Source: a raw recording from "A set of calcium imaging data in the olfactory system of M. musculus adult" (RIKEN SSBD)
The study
In vivo two-photon GCaMP imaging of the adult mouse olfactory system, from sensory neurons to mitral/tufted cells, comparing activity during nasal airflow and during odors at several dilutions.

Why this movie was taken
It is one of many recordings, not chosen for what it shows, so it may be uneventful. A living, tracheotomized mouse has GCaMP3 (brighter when calcium rises) in mitral/tufted cells; that these are dendrites in glomeruli is inferred. Odor: octylamine 1:100 (inferred from the label), for 12 s. Onset near 55 s is inferred, not recorded, so the end would be near 67 s. Artificial sniffing, about one cycle per 0.6 s (inferred). Both panels show the same 481 x 24 µm strip, 0.66 µm per pixel. Top: fluorescence, lightly smoothed. Bottom: dF/F against 48-53 s, blurred 4 µm: black no change, red +30%, yellow +80%, white +150% or more, blue -25%, cyan -50%. 256 frames, 0.109 s apart, each the mean of 3 scans, cover 48.0-75.9 s of an 81 s recording. Detector offset is not subtracted; motion and bleaching are uncorrected.

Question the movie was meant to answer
Does fluorescence in this strip change around the odor period, and if so where, when and in which direction?

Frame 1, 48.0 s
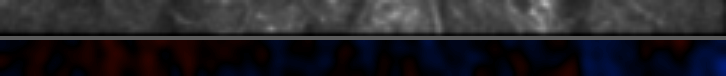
Mitral and tufted cells, the output neurons of the olfactory bulb, are at rest here before odor, expressing GCaMP3, which brightens when calcium rises. The strip probably crosses several glomeruli, where each cell's apical dendrite tuft receives glutamate from the axons of sensory neurons that share one odorant receptor. The unevenly bright, finely textured patches, with a few thin processes between dimmer gaps, fit dendritic neuropil, though resting brightness also depends on how much GCaMP3 each cell makes.

In other work, inhaled odor drives receptor axons, and dendritic calcium rises through glutamate receptors and voltage-gated channels. Periglomerular and short-axon cells can counter this by inhibiting sensory terminals and tufts, so some glomeruli brighten while others dim below rest. Airflow alone can also excite sensory neurons mechanically, and artificial sniffing makes this input rhythmic. Octylamine, an amine, will test which glomeruli here are tuned to it or suppressed by it.

For now GCaMP3 departs only weakly from its 48–53 s average, slightly above it toward one end of the strip and below it toward the other. Sniff-locked or spontaneous activity could do this, but so could slight tissue movement or noise, and one frame cannot separate them.

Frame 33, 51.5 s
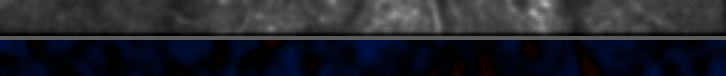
The mitral and tufted cell dendrites stay near resting calcium, as expected before odor. The clearest departure is a weak GCaMP3 rise that appears in different structures in turn: the central patch by about 4% and its thin bordering process by about 8% at 49.2–49.3 s, then the brightest spots by about 10% at 49.5 s. By 49.9 s all are back near baseline. Brief tuft depolarizations from airflow-driven sensory input or spontaneous bursting could do this, since tufts within a glomerulus are coupled by gap junctions and spilled-over glutamate in other work. But the thin process and the bright spots are the sharpest structures in the strip, where a small focus shift would also show first, so calcium is not secure.

By 51.5 s nearly the whole strip sits 2–3% below its average. So uniform a dip suggests a common cause, such as slight tissue movement or a shared lull in input, rather than glomerulus-specific inhibition. The end-to-end difference at 48.0 s did not last, so it was a fluctuation, not a stable pattern.

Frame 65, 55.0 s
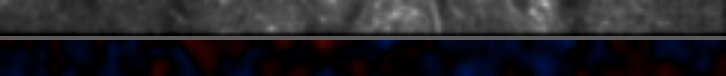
The mitral and tufted dendrites are still near rest as the inferred odor onset arrives, but one neuropil patch is now flickering on its own. This patch, just past the dark gap beside the brightest spots, shows a GCaMP3 rise of about 10% at 52.6 s and again at 54.2 s, still visible at 54.5 s. It is slightly below baseline at 53.3 s and back near baseline by 55.0 s. Both rises end sharply at the gap; the first has a fainter counterpart across it, the second hardly any.

Repetition within the same border makes brief shared excitation of one glomerulus's tufts more plausible, perhaps from airflow or spontaneous bursts, since both rises precede the expected odor. They come 1.6 s apart, so they do not follow every sniff. A much fainter ripple of about 1% at the 0.6 s sniff period does run through this patch and the dim neuropil beside the bright spots, as a weak airflow drive would produce.

The strip-wide dip at 51.5 s had largely broken up by 52.0 s, so it was transient. Neuropil nearer the other end drifts 2–3% low from about 53.5 s and recovers at 55.0 s, which sets the size of dip that arises without odor. No odor response is visible yet.

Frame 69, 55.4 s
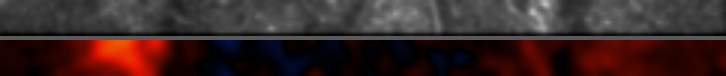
The odor response has probably begun: mitral and tufted dendrites in one glomerulus-sized patch, dim at rest, are rapidly filling with calcium. GCaMP3 rises faintly there at 55.2 s, reaches about 15–20% by 55.3 s and 30–40% by 55.4 s, far above the earlier flicker. The core is about 50 µm wide and falls off steeply at the adjoining dim gap, while structures elsewhere stay in place, so tissue movement is a poor explanation.

The speed and the border fit one inhalation bringing octylamine to sensory neurons whose axons release glutamate onto this patch's tufts. Because onset time is only inferred, its match with 55 s is not independent proof.

At 55.4 s the flickering patch beyond the far gap also rises, by about 10%, with a similar rise beside the brightest spots. That could be a weaker or later odor response, or another spontaneous rise. The central neuropil stays near rest, its slight dips no larger than flicker, so neither excitation nor suppression is evident there.

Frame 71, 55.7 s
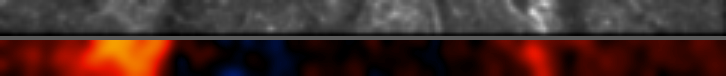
The mitral and tufted tufts in the responding glomerulus-sized patch are still gaining calcium, but more slowly: GCaMP3 goes from about 50% to roughly 60% above baseline by 55.7 s, after its steep start. The first burst of receptor-axon glutamate is probably giving way to weaker input or local inhibition, although GCaMP3's own kinetics also shape this curve.

Dendrites on the side away from the dim gap now join in, rising from near rest to perhaps 20%, while the gap still stops the signal on the other side. They may be the same glomerulus's periphery, a weaker or later neighbour, or out-of-focus glow.

A narrow, slanting band along the brightest spots strengthens to about 25% and holds, suggesting a dendrite or small tuft with its own input. Its sharp edges make it sensitive to slight movement. The previously flickering patch beyond the gap levels off near 10%. Its rise came together with those of the first patch and the band, so a weak response to the same inhalation is at least as likely as another chance fluctuation. Central neuropil remains near rest, without convincing suppression.

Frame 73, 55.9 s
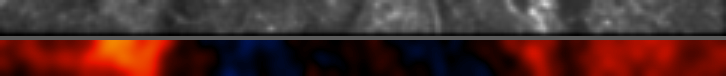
The mitral and tufted dendrites beyond the far gap are gaining calcium again, while the first responding patch has passed its initial peak. GCaMP3 beyond the gap climbs from about 10% to 20–25% above baseline within 0.2 s, mostly in the last 0.1 s, and does so across the whole patch out to the strip's end. The dim gap itself stays lower.

This rise comes about half a second after the one at 55.4 s, close to the inferred sniff cycle. Inhalation-driven glutamate release from receptor axons could therefore be exciting these tufts on each sniff. Two rises do not establish a rhythm, and this patch also flickered before odor.

The first patch eases from about 60% to 50–55%, and the slanting band weakens slightly, as if input were falling between inhalations. Central neuropil dips a few percent over a wider area, still too little to call inhibition.

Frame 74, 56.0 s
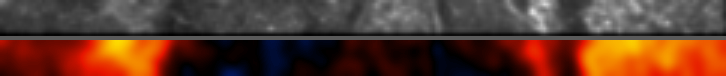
The mitral and tufted dendrites beyond the far gap now gain calcium strongly as a group: GCaMP3 jumps from about 20–25% to about 60% above baseline beside the gap within 0.1 s, and to about 40% toward the strip's end. Their fine processes also brighten in the raw fluorescence without shifting, and the gap stays low, so movement is unlikely. The patch spans roughly 100 µm, so its stronger and weaker parts may belong to more than one glomerulus.

The first patch climbs again at the same moment, to about 60–70% at its core, and the slanting band recovers slightly. Its easing at 55.9 s was therefore a trough, not the end of its rise. A shared second surge about 0.6 s after the first fits another inhalation driving receptor axons. The far patch, weak on the first surge, perhaps needs more octylamine to accumulate or is released from early inhibition. Central neuropil stays near rest.

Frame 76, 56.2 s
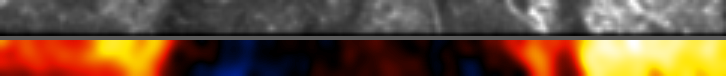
The mitral and tufted dendrites beyond the far gap are now the most strongly responding in the strip, and calcium spreads through nearly the whole patch. GCaMP3 there climbs from about 60% to about 100% above baseline by 56.1 s, then more slowly to 120–130% in its brightest part. The strip's end follows at about 95%, and fine processes brighten in place. This slowing probably reflects waning inhalation-driven glutamate input, local inhibition or GCaMP3 kinetics.

The first patch's core gains only about 15%, yet the dendrites on its outer side roughly double, from 15–20% to about 35–40%, right out to the strip's other end. Glow from the core, which I allowed at 55.7 s, would scale with it, so these dendrites probably have their own, later input, perhaps as a neighbouring glomerulus.

The slanting band reaches about 45–50%. Neuropil on the inward side of the first patch, beyond the dim gap, again dips several percent in places; its recurrence hints at lateral inhibition, but the dip is small, shifts position and is hardly larger than the drift seen there before odor.

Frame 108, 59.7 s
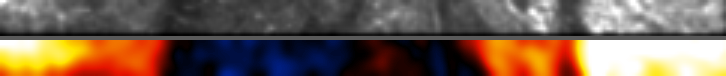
The mitral and tufted dendrites climb in sniff-sized steps and separate into fast, waning and slow, building odor responses. The first patch makes a third surge to 80–90% at 56.8 s, then drops to about 40–45% by 57.6 s and 35% by 58.5 s, while its outer neighbour climbs from about 40% to nearly 120%. These opposite courses strengthen the case for two glomeruli. Receptor adaptation or presynaptic inhibition could weaken the first, while accumulating octylamine probably recruits the second; glutamate input to single glomeruli can adapt or build over successive inhalations in other work (PMC8059884).

Dim neuropil beside the slanting band joins in stepwise from 56.9 s, with crests at 57.5, 58.2 and 58.8 s carrying it to about 60%; its texture emerges in place, as expected of calcium entry. The far patch reaches the map's 150% ceiling by 56.8 s and dips below it on some sniffs, as at 59.5 s. The 0.6 s spacing of these crests ties the rise to inhalation.

Neuropil inward of the first patch now averages 5–6% below rest over roughly 90 µm, sliding down from about 56.3 s as the far patch surges. I called this dip small and shifting, but its persistence favours suppression; bleaching alone should not spare the adjoining central patch, which is 4–5% above rest. In other work such suppression usually comes with reduced glutamate input (PMC8059884).

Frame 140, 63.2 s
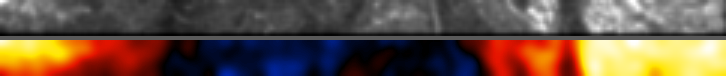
The mitral and tufted dendrites are losing calcium while octylamine should still be flowing, but glomeruli decline at different rates and most still rise and fall on every sniff. The first patch falls most: GCaMP3 drops from about 50% to 30% above baseline by 60.3 s, recovers to nearly 40% at 61.0 s, falls below 20% at 62.0–62.7 s and ends near 20–25%. Its outer neighbour stays far higher, easing from about 120% to 90%, which further supports separate glomeruli. Neuropil beside the slanting band slips from crests near 60% to about 30–35%. The far patch now drops below the map's ceiling on each sniff, to about 130% at first and 110–115% later, and recovers to 135–140% in between.

These swings repeat every 0.6 s, and the outer neighbour and dim neuropil crest about 0.15–0.2 s after the far patch, so their receptor axons are probably driven later in the same inhalation. Such unequal losses argue against bleaching alone. Receptor adaptation or presynaptic inhibition probably weakens glutamate input, most in the first patch.

Neuropil inward of the first patch stays about 5–7% below rest, consistent with sustained suppression. By 63.2 s a shallower dip lies between the central patch and the slanting band, where bleaching or slight movement could contribute.

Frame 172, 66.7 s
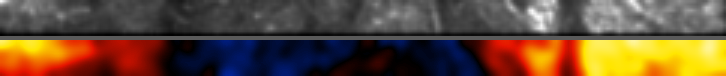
The mitral and tufted dendrites are still driven as the inferred odor end approaches, but the first patch now swings slowly while the others pulse with each sniff and drift down. Its GCaMP3 signal falls to about 15–20% at 63.8 s, jumps to about 40% at 64.5 s, sinks near 10% by 65.4 s, rebounds to 40% at 66.3 s and halves again by 66.7 s. Each rebound fills the patch up to the same dim gap, so it probably reflects renewed glutamate input to one glomerulus. The two rebounds are 1.8 s apart, about three sniffs, and the sniffs between them raise the patch little, so its tufts answer only some inhalations, perhaps because adaptation or local inhibition must first subside. These tufts therefore still respond, making simple receptor exhaustion less likely.

The far patch swings by 15–30% every 0.6 s while easing from crests near 135% to about 110%, probably through adaptation or inhibition, with bleaching possibly contributing. The outer neighbour and the dim neuropil crest roughly a quarter-cycle later, consistent with separate glomeruli at different sniff phases. Neuropil inward of the first patch stays about 6–8% below rest, consistent with continued suppression; the slanting band pulses between about 50% and 70%.

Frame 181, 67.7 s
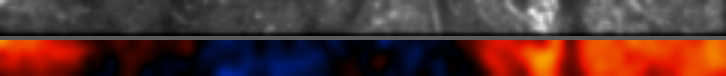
The mitral and tufted dendrites are probably losing their odor drive: after one last surge, calcium falls rapidly in the main responding patches. The far patch's GCaMP3 rises from about 90% to 110–120% above baseline by 67.0 s, then drops to roughly 75% at 67.4 s and 40–45% at 67.7 s, much faster than its earlier drift. Its next sniff crest, due near 67.6 s, does not come, so this is more than a trough. Bleaching cannot explain so sudden a fall; octylamine clearing and sensory axons releasing less glutamate fit better, with GCaMP3's own decay setting part of the pace. The inferred end near 67 s agrees but is not independent proof.

The first patch stays near 20–25% at 66.8–67.0 s while its outer neighbour dips, then the neighbour crests at 67.3–67.4 s as the first patch fades. This fits two glomeruli with different timing. By 67.7 s the first is nearly at rest, its neighbour near 25–35%.

The slanting band weakens more slowly, from about 80% to 55%, suggesting longer-lasting input or slower calcium clearance. Inward neuropil remains about 6% below rest, so any suppression has not visibly lifted.

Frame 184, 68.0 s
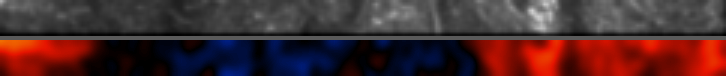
The mitral and tufted dendrites keep losing calcium, with no new surge to refill the far patch. Its GCaMP3 falls from about 40–45% to 20–25% above baseline in 0.3 s, roughly halving again as it did just before. A full second has passed since its 67.0 s peak, well beyond one 0.6 s sniff cycle, so a sniff trough cannot explain the fall. Receptor axons have probably stopped releasing most of their odor-driven glutamate, leaving calcium clearance and GCaMP3's own decay to set the pace. A small spot and the strip's end remain near 30–35%, perhaps tufts with longer-lasting input.

The slanting band now falls too, from about 55% to 35%, so its slower start was a delay rather than lasting independence. The outer neighbour changes least, staying near 30%, while the first patch reaches rest. The dim neuropil beside the band makes a small crest at 67.8–67.9 s, so its sniff-timed input continues. Inward neuropil remains about 5–7% below baseline: any suppression outlasts the falling excitation, though bleaching could contribute.

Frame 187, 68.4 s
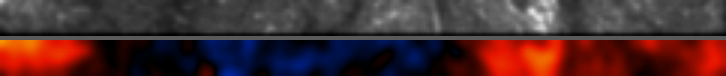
The mitral and tufted dendrites no longer decline together: the far patch keeps losing calcium while the outer neighbour and slanting band gain a little. Most of the far patch's GCaMP3 falls from about 20–25% to 10–15% above baseline by 68.4 s, more slowly than before, as expected when glutamate drive has largely ended and calcium clearance and indicator decay remain. The strip's end stays higher, near 25%.

The outer neighbour dips slightly at 68.1–68.2 s, then rebounds to about 40%, and the slanting band climbs from about 35% to 45%, with its adjoining dim neuropil also rising. Passive decay cannot produce these rises, so the loss of drive I inferred at 68.0 s does not extend to every tuft. The dim neuropil's last crests, at 67.2 and 67.8 s, put this one on the same 0.6 s beat. Residual octylamine or airflow on each new sniff is therefore probably still exciting these tufts.

The first patch stays near rest. Inward neuropil remains about 5–6% low; a shallower dip of 2–3% now crosses much of the central patch, weakening my earlier case against bleaching if it lasts.

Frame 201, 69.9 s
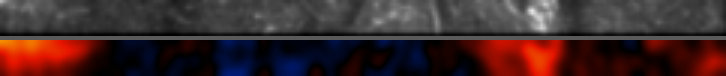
The mitral and tufted dendrites now separate into tufts that are falling silent and tufts that still receive input on each sniff. The outer neighbour's GCaMP3 crests at 68.5, 69.1 and 69.7 s, strongest at 69.1 s with about 55–60% in its core, with troughs of 35–40% between. Crests 0.6 s apart match the rhythm it showed during odor. The dim neuropil beside the slanting band crests within about 0.1 s of it on the same sniffs, so a shared inhalation is more likely than separate spontaneous bursts. Its swings of about 6% either way are several times the 1% ripple that airflow alone gave before odor, which favours residual octylamine, though airflow could act on tufts left more excitable.

The far patch shows no comparable rebounds: most of it sinks from 10–15% to about 5%, and the strip's end from about 25% to near 15%, as calcium clears. The slanting band falls to about 25% at 68.7 s and then climbs back over successive sniffs to about 45% at 69.6 s, so it too is being driven again.

The first patch stays near rest and inward neuropil eases to about 3–4% low. The central patch's shallow dip is fading, which counts against bleaching.

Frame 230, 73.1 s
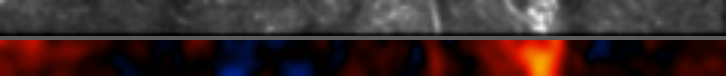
The mitral and tufted dendrites of the outer neighbour gradually lose their lingering drive, sniff by sniff and well after the far patch. Their GCaMP3 crests stay near 50% above baseline until 70.9 s, then shrink to about 40% at 71.4 s, 30% at 72.6 s and 25% at 73.3 s, with troughs down to about 15% at 73.1 s. Residual octylamine reaching its receptor axons is probably thinning out, with calcium clearance setting the fall between sniffs. The dim neuropil beside the slanting band keeps the same 0.6 s beat while also shrinking slowly.

The slanting band does the reverse, climbing to about 60% by 71.2 s and staying there. A delayed after-odor response or release from inhibition could explain this. It still ripples with each sniff, in nearly the same phase across its width, which sideways movement would not produce, and the measured sideways drift of under 1 µm is too small for such a gain. A thin process nearby also brightens by about 10%, so a slow change of focal depth could add to it.

The far patch dips 2–4% below rest beside the gap, then largely recovers by 73.1 s, perhaps a brief post-odor inhibition. Inward neuropil's dip shrinks mainly to two spots and the central patch's disappears; bleaching does not reverse, so fading suppression gains some support.

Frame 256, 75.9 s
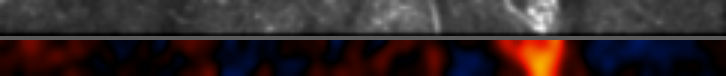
The mitral and tufted dendrites are mostly back near resting calcium, but the outer neighbour is still nudged by each sniff. Its GCaMP3 crests at 73.8, 74.5, 75.0 and 75.7 s; the one at 74.5 s is the largest, about 25% above baseline up to its usual inner border, and the later ones are near 10–15%. The dim neuropil beside the slanting band crests at nearly the same moments and fades with it, which fits repeated inhalations carrying a dwindling residue of octylamine, with airflow possibly contributing.

The far patch, the strongest responder, sinks again after 74 s and stays about 2–4% below rest across much of its width, so the dip I called brief was not. Post-odor inhibition or afterhyperpolarization could cause this; bleaching or focus drift could too, though the central patch sits slightly above rest.

The slanting band stays near 60% and still ripples on each sniff, so part of its signal is probably calcium, such as a delayed after-odor response. A slow change of focal depth, hinted at by the thin process that also stays brighter, cannot be excluded. Inward neuropil is back at rest on average, with only small, shallow dips.

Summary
Mitral and tufted cell dendrites receive glutamate in glomeruli from sensory axons sharing one receptor, so an odor excites some glomeruli and can suppress others through local interneurons. Until 55 s the dendrites stayed near resting calcium, with weak flicker and a sniff-timed ripple of only about 1%. From 55.2 s the first patch filled with calcium, reaching about 60% above baseline by 55.7 s and 80–90% at 56.8 s. The far patch surged from 56.0 s and reached the map's 150% ceiling by 56.8 s. The first patch's outer neighbour and dim neuropil beside the slanting band built up in sniff-sized steps, while inward neuropil settled about 5–7% below rest. The far patch, the outer neighbour, the dim neuropil and the slanting band pulsed every 0.6 s, and responses declined unevenly, probably through adaptation or inhibition. After 67.0 s the far patch lost most of its signal within a second, as expected when glutamate drive ends. The outer neighbour and dim neuropil kept pulsing on each sniff, ever more weakly, to the end. By 75.9 s most dendrites were near rest; the slanting band stayed near 60%, probably partly calcium, with a focus change not excluded.

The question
Yes: calcium changes around the odor period, in both directions. The first patch rises from 55.2 s (strong at 55.7 s), the far patch weakly from 55.4 s and strongly from 56.0 s, and the outer neighbour and dim neuropil over the next seconds (59.7 s). Inward neuropil falls about 5–7% from about 56.3 s. Most excitation collapses after 67.0 s (68.0 s), though the outer neighbour and dim neuropil outlast it. Three other octylamine trials of the same strip repeat these places, times and directions, including the small decrease. The movie answers clearly for where and when the large increases occur, but less so for cause: the decrease is small, motion and bleaching are uncorrected, and without recorded odor timing or an odorless trial the link to octylamine stays an inference.

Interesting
1. Adjoining first and outer patches behave differently: one rises early, wanes and then answers only some sniffs, with late rebounds 1.8 s apart, while the other builds late and pulses on every sniff. They are probably two glomeruli with different sensitivity and timing (fairly confident). Recorded airflow, a dilution series and anatomical glomerular borders would test this.

2. Inward neuropil stays low during odor and recovers by about 75 s, while the far patch dips 2–4% below rest afterward. Both recur in the other trials, so suppression is plausible (moderate for the first, low for the second), probably with reduced glutamate input, as found in other work (PMC8059884). Motion-corrected blank trials, local GABA-receptor block and imaging of sensory terminals would test this.

3. The outer neighbour and dim neuropil crest every 0.6 s during odor and for at least 8 s after, about 0.15–0.2 s later than the far patch did during odor. The after-odor swings are several times the ripple before odor, so residual octylamine is likelier than airflow alone (moderate confidence). Pausing artificial sniffing, clean-air trials and a photoionization detector would separate them.

